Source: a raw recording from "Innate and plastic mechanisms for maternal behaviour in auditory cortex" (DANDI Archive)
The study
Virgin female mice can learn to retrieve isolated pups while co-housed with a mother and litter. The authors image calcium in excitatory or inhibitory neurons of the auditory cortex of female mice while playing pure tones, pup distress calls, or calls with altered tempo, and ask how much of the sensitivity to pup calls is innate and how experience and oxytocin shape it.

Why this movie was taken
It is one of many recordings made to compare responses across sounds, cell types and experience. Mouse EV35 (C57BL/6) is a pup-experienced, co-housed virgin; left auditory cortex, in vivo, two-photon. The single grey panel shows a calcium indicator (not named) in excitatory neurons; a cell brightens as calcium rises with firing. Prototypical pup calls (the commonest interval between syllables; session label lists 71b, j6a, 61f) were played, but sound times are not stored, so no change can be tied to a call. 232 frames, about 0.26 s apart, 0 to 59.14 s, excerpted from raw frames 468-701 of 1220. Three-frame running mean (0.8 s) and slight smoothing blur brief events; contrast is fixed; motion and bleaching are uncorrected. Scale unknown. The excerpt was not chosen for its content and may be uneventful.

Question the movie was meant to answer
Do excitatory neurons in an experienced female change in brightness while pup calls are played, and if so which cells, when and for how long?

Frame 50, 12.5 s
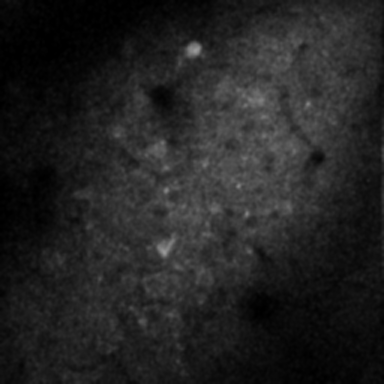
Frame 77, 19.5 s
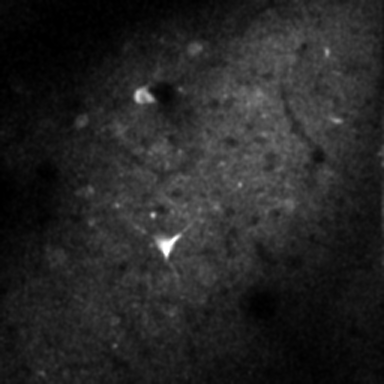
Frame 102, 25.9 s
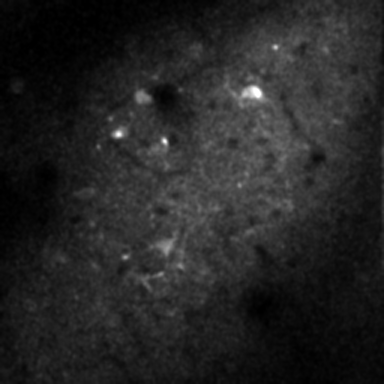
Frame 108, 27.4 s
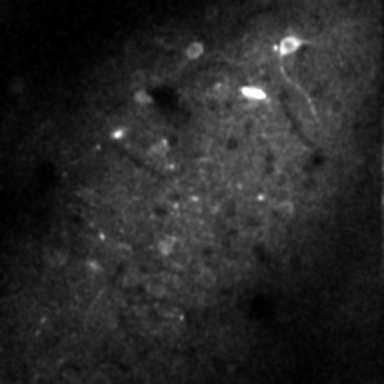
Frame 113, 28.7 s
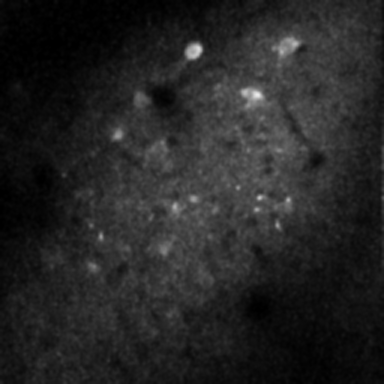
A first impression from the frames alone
A spot beside the thin-vessel soma lights about a second before the soma, and once without it. Seen: a small spot next to this soma is visible at 25.9 s and brilliant at 26.9 s, while the soma is only a faint ring. At 27.4 s the soma and its long dendrite are brilliant and the spot has already weakened. A spot at the same place is present at 13.3 s without a clear somatic response. The notes describe the soma but not this precursor. Known: back-propagating spikes should fill soma and proximal dendrite nearly together at this frame rate. Inference: the spot may be a dendritic segment of this cell undergoing a local calcium event that precedes firing and sometimes fails to trigger it. It could equally be a dendrite or bouton of another cell that is active first. The cell's strong response near 54 s shows no obvious leading spot, so the link is not fixed.

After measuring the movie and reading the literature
Bright spot beside neuron probably belongs elsewhere
A tiny spot beside one mouse auditory-cortex nerve cell lit up about a second before the cell once, but in eight of nine flashes over three one-minute clips the cell did not clearly follow, so the spot is probably part of a different cell, although no depth scan exists to prove it.

What cannot be tested comes first: there is no z-stack, no sound timing and no access to the full recordings, so whether this spot joins this cell is not settled. Everything below concerns one spot and one neuron in one mouse.

The sequence is real. The spot, against the left edge of the soma, reaches half its peak at 25.89 s; the soma follows at 27.01 s and its long dendrite at 26.91 s. The soma is flat while the spot is near display saturation. At 13.3 s the spot lights at the same place, within 0.7 px, with almost no change in the soma core. Motion and the three-frame averaging cannot produce a lead of 4.4 frames.

The precursor reading is poorly supported. Two more clips show the same field (registration correlation 0.94 and 0.95). The spot flashes nine times in three clips. The soma clearly follows within 1.8 s in one of nine, and randomly shifted event times do as well 39% of the time. This depends on the cut: counting rises above only 7 grey levels, three or four of nine are followed, with P of 0.03 and 0.01, uncorrected over ten choices. Such small rises are no larger than the glow measured around the spot in one clip, but a weak link is not excluded.

When the soma fires most strongly, at 54 s, its processes fill while the outer half of the spot gains 1.7 grey levels against 169 in the soma. Local texture then matches that before the 26 s event (r = 0.87), so a gross focus change is unlikely. This is a single soma event.

The spot has another partner. A compact site 38 px away shares its activity in all three clips (r = 0.65, 0.69, 0.72). Repeating the whole-field search with shifted spot traces never matched it: 0.66 observed, at most 0.55 in 300 trials. Yet the partner exceeds its own null in only five of nine flashes, is silent at 13.3 s, and the correlation falls to 0.13-0.22 without the large events.

I infer, at about 70%, a bouton or cross-cut fibre of another neuron and a coincidental lead. Neither a common fibre nor its type is shown. Processes beside a soma are a known source of false transients (PMC8815790); isolated dendritic events were rare in motor cortex (PMC6821494). The source paper could not be opened, and the record mentions no such spots. Beyond one timed example, nothing new is left.

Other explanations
1. Part of this cell (dendrite or spine) with a local event preceding firing: about 13%. For: adjacency; one 1.1 s lead; at the low cut 3-4 of 9 events followed; edge patch lights with the spot at 8 s in rec_15980556 and about 2 s after it at 13 s. Against: dark at 54 s; no clear soma response in 8 of 9; shared activity with a site 38 px away.
2. Shared drive, e.g. one call recruiting both cells in sequence: about 10%. Fits weak coupling. Sound times are not stored, so untestable.
3. Bouton of another cell that drives this soma: about 5%. Against: 1.1 s is too long for one synapse (established knowledge), 1 of 9 clear followers.
4. Artefact of motion, focus or processing: about 2%. Frame-to-frame shifts at frames 99-106 are under 1 px, signal is tens of sd, and the spot recurs at the same registered place in three movies.
Processing: the 3-frame centred mean widens onsets by about one frame each way, equally for spot and soma; it cannot make a 4.4-frame lead. Fixed contrast clips the spot peak, which can shift half-maximum slightly but not the 5 sd onsets (101 against 106). Smoothing and single-plane projection can make separate processes look joined to the soma. The 59 s excerpt limits counts to nine events.

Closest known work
Nearest: PMC8815790 (TUnCaT; passages opened): axons and dendrites next to a segmented neuron add false transients; its Figure 1 caption describes one at a soma that came from a dendrite. Same: another process at a soma's border. Differs: an unmixing method, no one-second lead. What is left as new: only one timed example, not a new phenomenon.
PMC12121936 (SUBPREP; passages opened): one structure can appear as disconnected ROIs far apart, grouped by correlated activity; r>0.7 in two environments taken as the same axon. Our r is 0.65-0.72 in three clips, so two of three fall at or below that cut.
PMC6821494 (passages opened): in motor cortex most dendritic transients coincide with global events, isolated ones rare. Differs in tracing one cell's tree.
PMC6664352 (review; passages opened): boutons, spines and dendrites all give local calcium signals that are hard to interpret alone.
PMC6974354 (opening seen in search only): strong soma-dendrite coupling in layer 5.

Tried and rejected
First batch for the other movies printed nothing; rerun as a check. Motion-induced lead rejected. Soma light spilling into the spot: rejected at 13 and 26 s, accepted at 33 s. Edge patch (293,37) as a hidden follower: 3 of 9 spot events followed within 3 s against 1.9 expected, P=0.27. Resting spot contrast as a focus check (10.9 before 54 s, 10.1 before 26 s) not relied on: the ring used lies away from the soma, and no clear resting spot is visible in a check. The soma cut of 12 was not fixed in advance; a check scans it. Broad compact-event detector: 494 events in the main movie, 1050 and 839 in the same-field movies, 2106 in the other mouse; display contrast and smoothing differ, so not comparable rates, and noise is included.

